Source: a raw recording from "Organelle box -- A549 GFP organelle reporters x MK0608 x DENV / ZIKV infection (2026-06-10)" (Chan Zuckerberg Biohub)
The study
Live human A549 lung adenocarcinoma cells carrying a GFP organelle marker and an mCherry virus reporter are filmed in 3D on a spinning-disk confocal, with or without infection, and with the replication inhibitor MK-0608 or its solvent DMSO.

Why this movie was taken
It is one of 16 fields of the Zika virus plus DMSO condition, in a collection comparing infection and drug arms; it was not chosen for what it shows. Top left: GFP-TOMM20 (mitochondrial outer membrane), maximum projection that may not span the whole cell depth. Top right: label-free phase, one plane. Bottom left: mCherry pAL17, a ZIKV translocation sensor; from general knowledge, such sensors are ER-anchored and designed to enter the nucleus when cut by viral protease. Bottom right: merge, GFP green, mCherry magenta. Four frames, at 0, 6, 12 and 18 h after the first; filming began a few hours after virus addition, dose not given. 0.352 µm per pixel. Gamma 0.7, fixed contrast, brightest parts can saturate; no bleaching, drift or focus correction. Cells can move, divide or detach between frames.

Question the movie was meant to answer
Do sensor distribution, mitochondria or cell appearance change over 18 h in vehicle-treated cells exposed to Zika virus, and if so in which cells and when?

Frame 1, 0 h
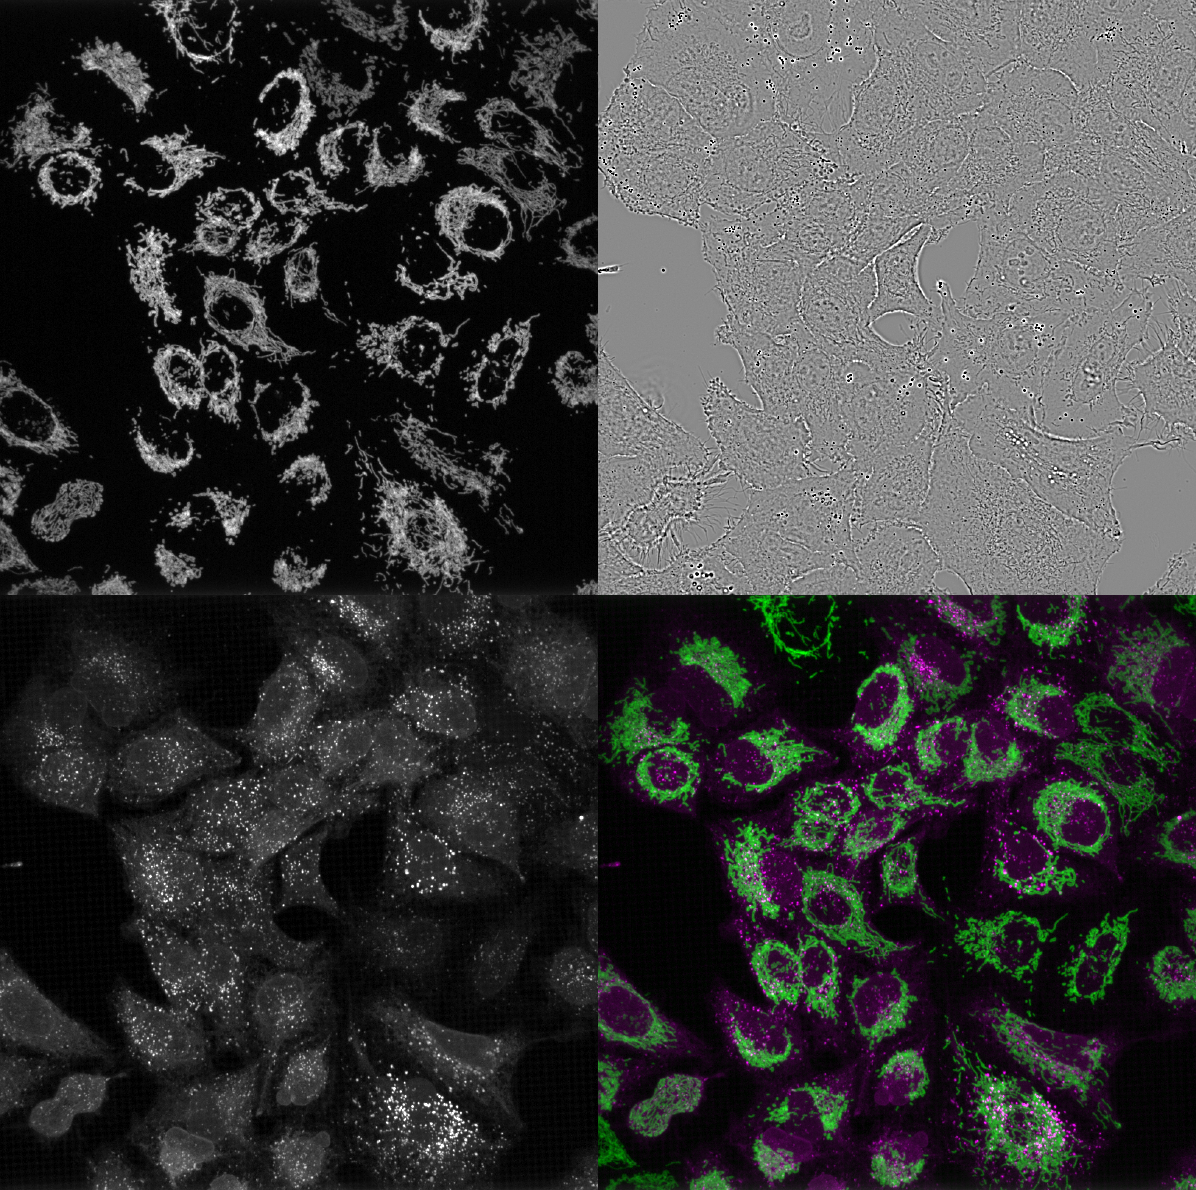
These A549 cells are an epithelial-derived host for Zika virus, a flavivirus that copies its RNA on remodelled ER membranes. Its NS2B-NS3 protease cuts the viral polyprotein, and the pAL17 sensor is designed to exploit this: intact, it should stay on the ER, and once cut, its mCherry part should move into the nucleus. GFP-TOMM20 marks the mitochondrial outer membrane, so the same cells can show whether their mitochondria fragment, collapse or relocate as infection proceeds. DMSO leaves replication unblocked.

A few hours after virus addition, the cells look healthy, lying flat in a nearly continuous sheet with a few gaps and no widespread rounding. Most keep tubular mitochondria wrapped around the nucleus or gathered in a crescent on one side, while some have shorter pieces at the network's edge. One compact, two-lobed cell pair, still tethered by retraction fibres, is probably finishing division. One elongated cell already holds a few small phase-bright bodies beside its nucleus.

The sensor outlines several nuclei with a thin rim, as an ER and nuclear-envelope protein should, and adds diffuse signal plus bright puncta, densest in one large, spread cell. Uninfected cells of the same line carry similar puncta, so these are not a sign of infection; they are possibly lysosomal mCherry or aggregates. Several nuclear regions carry modest diffuse signal, as they also do without virus, but no nucleus stands out strongly. Widespread cleavage is therefore not evident, though uninfected and early-infected cells cannot yet be distinguished.

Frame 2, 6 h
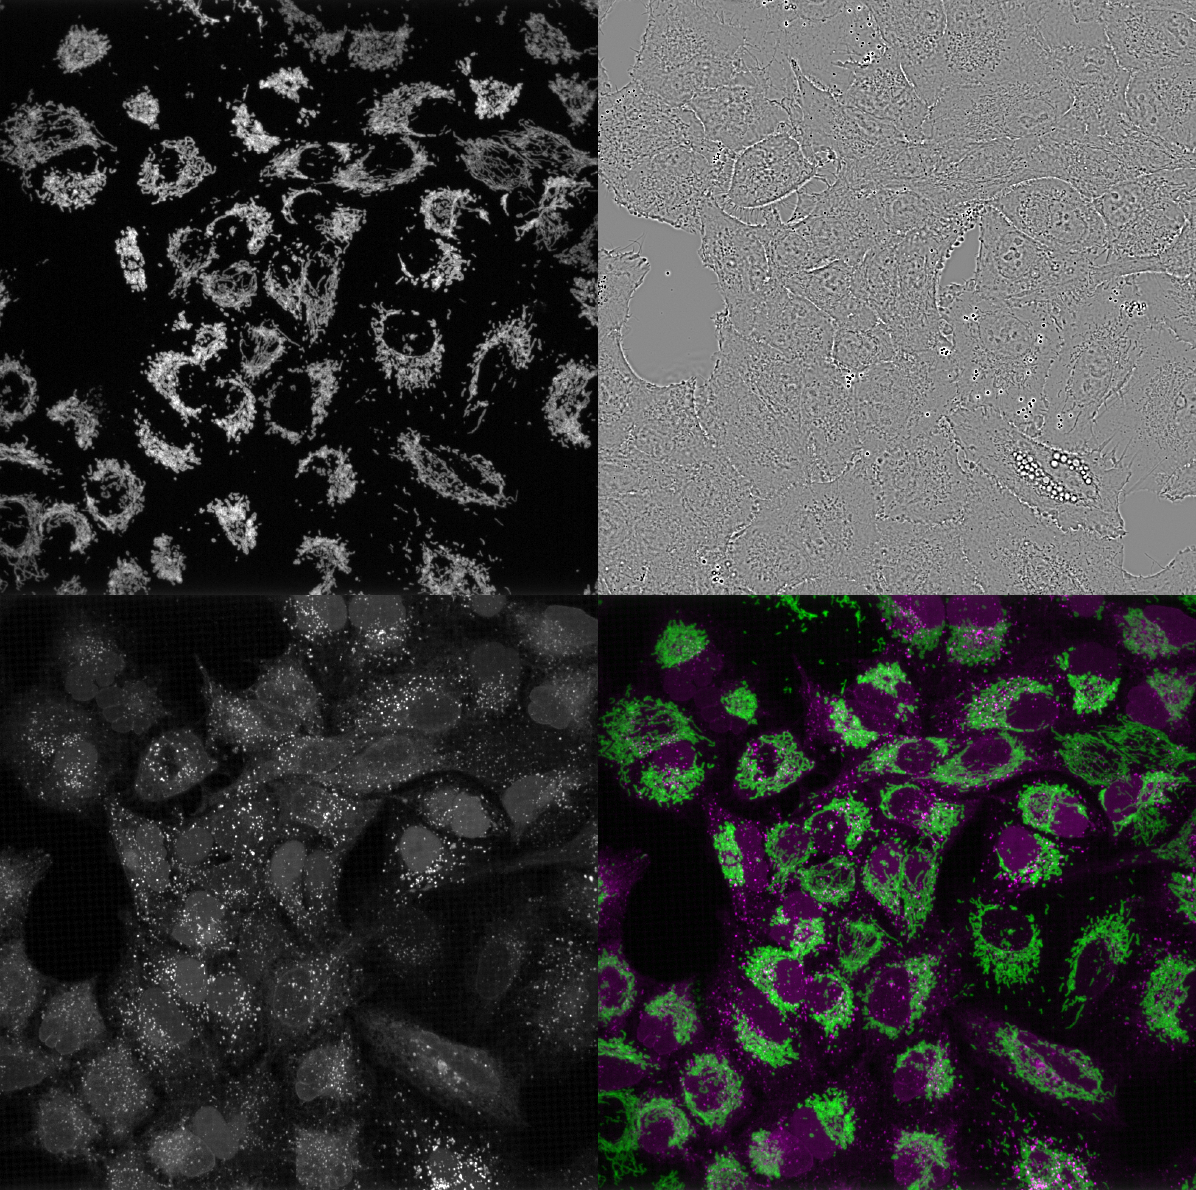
The virus is now probably making active protease in some of these cells: the pAL17 sensor fills perhaps a dozen nuclei as smooth ovals brighter than the surrounding cytoplasm. The clearest are two neighbours beside the small central gap. In one of them that can be followed, nuclear signal has about doubled since 0 h while its cytoplasm has dimmed, so mCherry has moved rather than simply been made in larger amounts. Uninfected DMSO-treated cells show no such shift over the same interval, which argues against a leaky sensor. Nuclear fill is still modest, and other nuclei remain no brighter than their cytoplasm; poorly expressing cells cannot report reliably.

Mitochondria in many cells are shorter and more tightly gathered beside the nucleus, while neighbours keep long tubules. Infection could be shifting fission and position, but cell movement and crowding could contribute. One compact cell on retraction fibres, with a sensor-free centre, is probably in mitosis, so the sheet is still dividing.

The elongated cell that held a few small phase-bright bodies at 0 h has filled with large, round ones, with mitochondria around them. They may be vacuoles, as Zika induces from the ER in other cells [PMC7697661], or lipid droplets; this cell has no clear nuclear sensor fill. The sheet remains largely attached, so sensor relocation precedes any widespread cell death.

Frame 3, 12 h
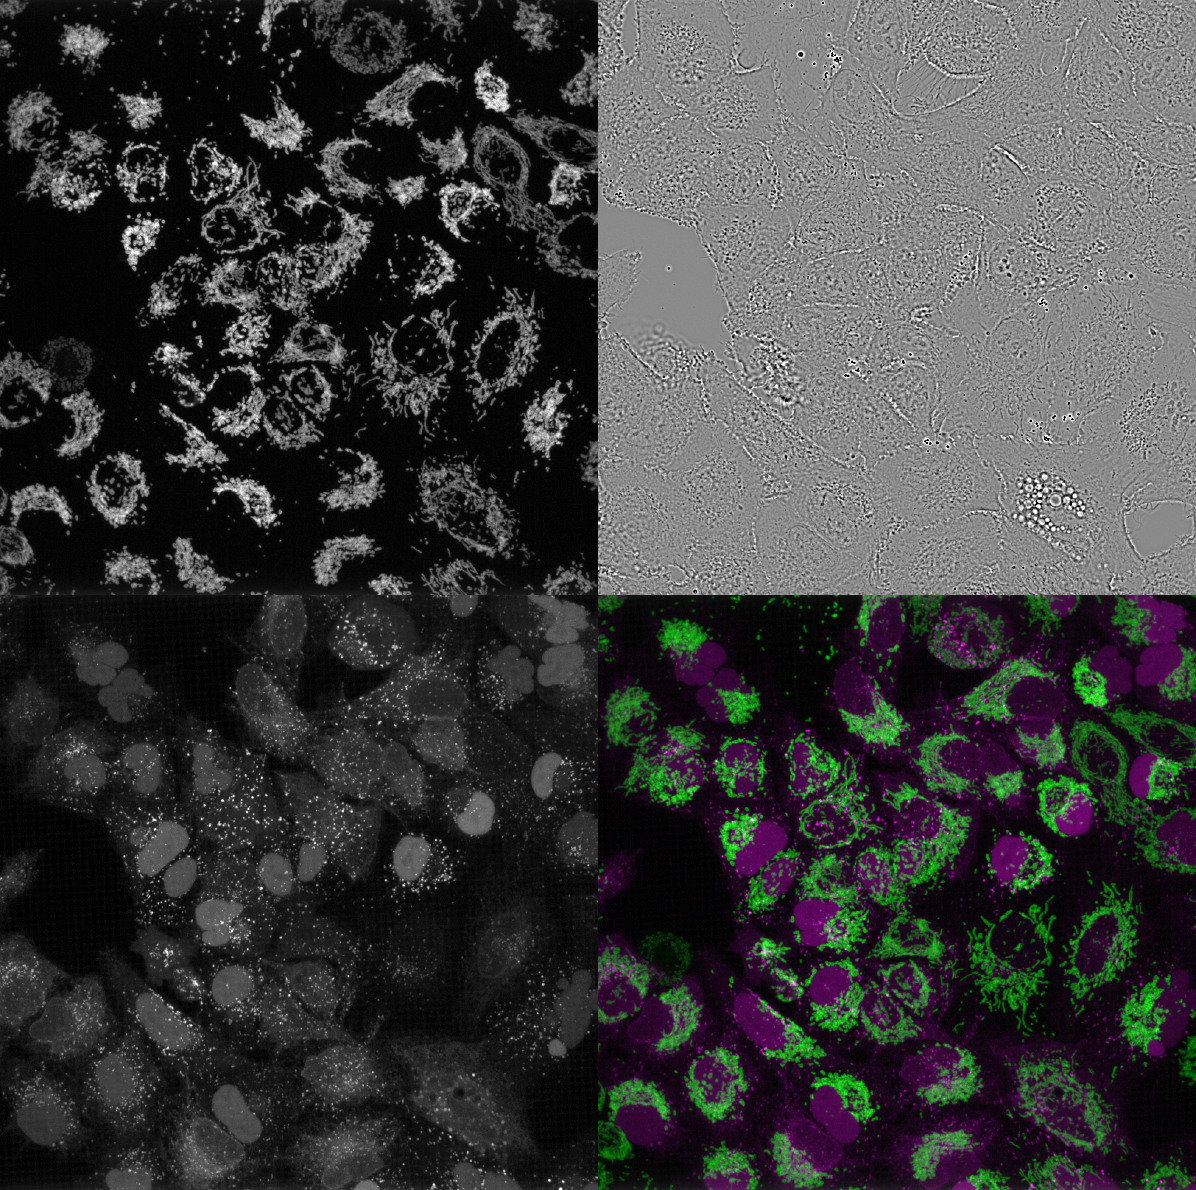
Cleavage of the pAL17 sensor is probably advancing to more cells and further within each. Many nuclei are now smooth, bright ovals against dimmer cytoplasm, most strikingly beside the cell-free gap and in a few cells across the sheet. The tracked nucleus beside the small central gap is now about three times brighter than at 0 h and its cytoplasm has lost most of its diffuse signal, as release from the ER predicts. Uninfected DMSO-treated cells still lack such nuclei, and infected cells given MK-0608 have only a few, so the fill depends on infection and largely on replication. The response remains uneven: some nuclei match their cytoplasm, and two weakly expressing neighbours with extended mitochondria cannot report clearly.

Several sensor-filled nuclei sit against a compact mitochondrial crescent, and some look lobed or indented. The lobed pair at the sheet's edge already had that outline at 6 h, before it filled, and lobed nuclei also occur without virus, so much of this shape belongs to the A549 line rather than to viral replication sites. Mitochondria are more broken up across the field, yet short ones also occur in cells without clear nuclear fill, so fragmentation does not track cleavage strictly.

The vacuolated cell's phase-bright bodies have regrouped around the nucleus and the largest has grown to about 4 µm; it excludes the sensor and shows no sensor rim, still without nuclear fill. One cell beside the gap has become coarse and granular, with condensed mitochondria, possibly early injury. The sheet otherwise stays attached and has narrowed its gaps.

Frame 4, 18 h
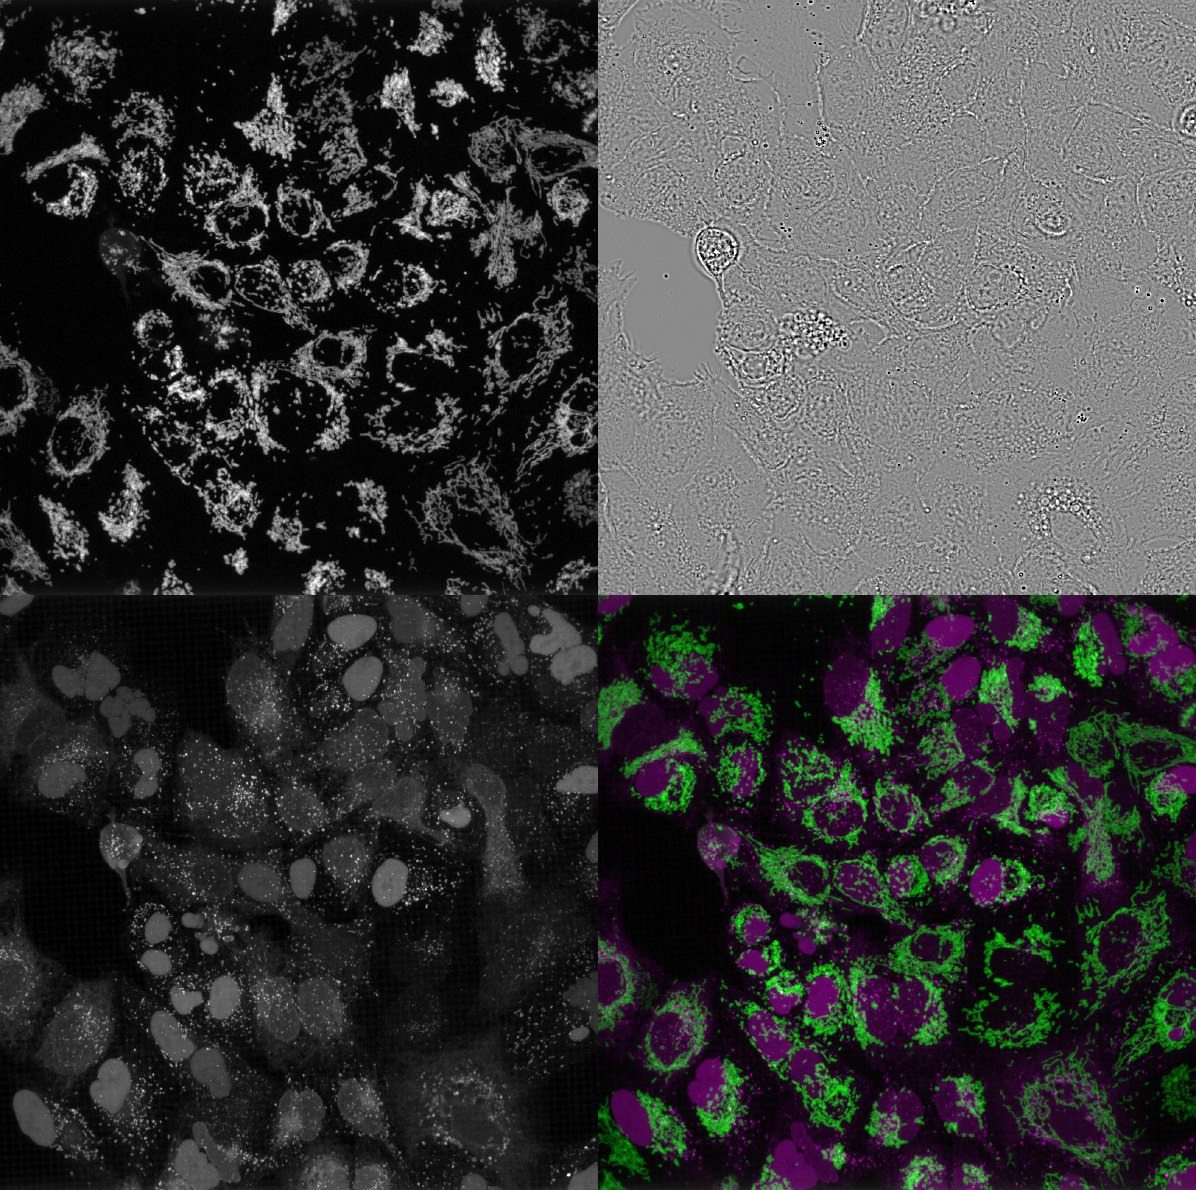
Injury is now emerging in a few cells, while sensor cleavage probably continues in the rest. Beside the gap, one cell has rounded up on a thin retraction tail, with hazy TOMM20 reduced to a few clumps. Nearby, a cell has become a cluster of granular, bleb-like bodies, its mitochondria broken and its sensor in several small rounded bodies, which suggests apoptosis with nuclear fragmentation. It, or the shrunken, bright-edged cell next to it, may be the coarse cell seen at 12 h. The best case for cleavage before injury is one of the two neighbours that filled first, at 6 h: its nucleus has shrunk from about 150 to 60 µm² and stayed bright in a cell now compact and raised, probably condensing. Zika could be killing these cells, but uninfected fields also hold an occasional dying cell, and detachment or mitosis could explain the rounded one.

The other early-filled neighbour keeps a normal-sized, bright nucleus, and bright pAL17 nuclei persist across the sheet, now including a prominent pair near the upper edge. Most such cells remain attached, so cleavage does not mean prompt death. Some neighbours still lack nuclear fill. Mitochondria are short around many nuclei but long in others.

The vacuolated cell now shows fewer, fainter phase-bright bodies around its nucleus, and its largest is gone, though the single phase plane may miss some. It keeps tubular mitochondria without nuclear fill. This weakens the case that its vacuoles marked advancing Zika damage.

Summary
Zika virus translates its polyprotein at the ER, where NS2B-NS3 protease cuts it. The pAL17 sensor is designed to be cut as well, releasing mCherry to the nucleus, while TOMM20 shows mitochondrial form. At 0 h, A549 cells form a flat, healthy sheet with mostly tubular mitochondria and sensor that is diffuse, punctate or outlining the nucleus. By 6 h perhaps a dozen nuclei exceed their cytoplasm in sensor signal, and by 12 h the contrast is much stronger: one tracked nucleus triples while its cytoplasm empties, and the field's total signal stays nearly level, so sensor is mainly redistributed. Bright nuclei persist at 18 h across much of the sheet, though some cells remain unfilled. Many mitochondrial networks shorten or gather beside the nucleus from 6 h, but long tubules survive in others. One cell beside the gap turns granular at 12 h. At 18 h a cell there has rounded up, a nearby cell has broken into bleb-like bodies, and one of the first cells to fill has a shrunken, probably condensing nucleus. Most cells with filled nuclei stay attached, so sensor relocation generally precedes any visible death.

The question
The movie answers much of it. Sensor distribution clearly changes: nuclear fill appears in some cells at 6 h, strengthens at 12 h and persists at 18 h, near the gap and across the sheet. A second infected DMSO field from this well does the same. Two uninfected DMSO fields never fill, and two infected fields given MK-0608 fill fewer nuclei and later, mostly at 12 to 18 h, so the change depends on infection and probably on replication. A dengue sensor of similar design began to relocate about 8 h after infection and reached half its maximum at about 14 h [PMC9640912]. Mitochondria change less consistently: breaks in the network rise by about a quarter over 18 h here, against under a tenth in the uninfected fields, but short mitochondria also occur in cells without nuclear fill. Cell appearance changes in few: one cell is heavily vacuolated from 6 h, one is granular at 12 h, and at least three are rounded, condensed or disintegrating at 18 h. Uninfected fields also hold an occasional dying cell, so virus-caused death is not shown. The comparison rests on few fields, and six-hour gaps make most individual cells and exact onset difficult to follow.

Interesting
1. Several sensor-filled nuclei are lobed or indented, but the upper-left cluster already had lobes at 6 h, before it filled, and uninfected cells have lobed nuclei too. Cleaved sensor may mostly reveal a shape common in this line; whether infection deepens some indentations is uncertain. Imaging SEC61B, viral dsRNA and lamin, with uninfected controls, would test this.

2. One cell with a few small phase-bright bodies at 0 h gains many large ones by 6 h, reaches about 4 µm at 12 h, then shows fewer and fainter ones by 18 h without nuclear fill. This may be a reversible vacuole or lipid-droplet response, possibly unrelated to infection. The growth is clear; the reversal is likely but seen in one phase plane. The largest body lacks a sensor rim, which gives no support to an ER origin. Lipid and endolysosomal dyes with frequent imaging would distinguish the options.

3. Two neighbours fill first, at 6 h, yet part ways: at 18 h one nucleus has shrunk to under half its area while the other stays large and bright. Early cleavage alone therefore does not set the time of injury. A caspase reporter with frequent imaging would show what does. Sensor puncta, meanwhile, remain around filled nuclei in nearly constant number and are as common without virus, suggesting an mCherry pool the protease does not release, perhaps in lysosomes; LAMP1 co-imaging would test that.

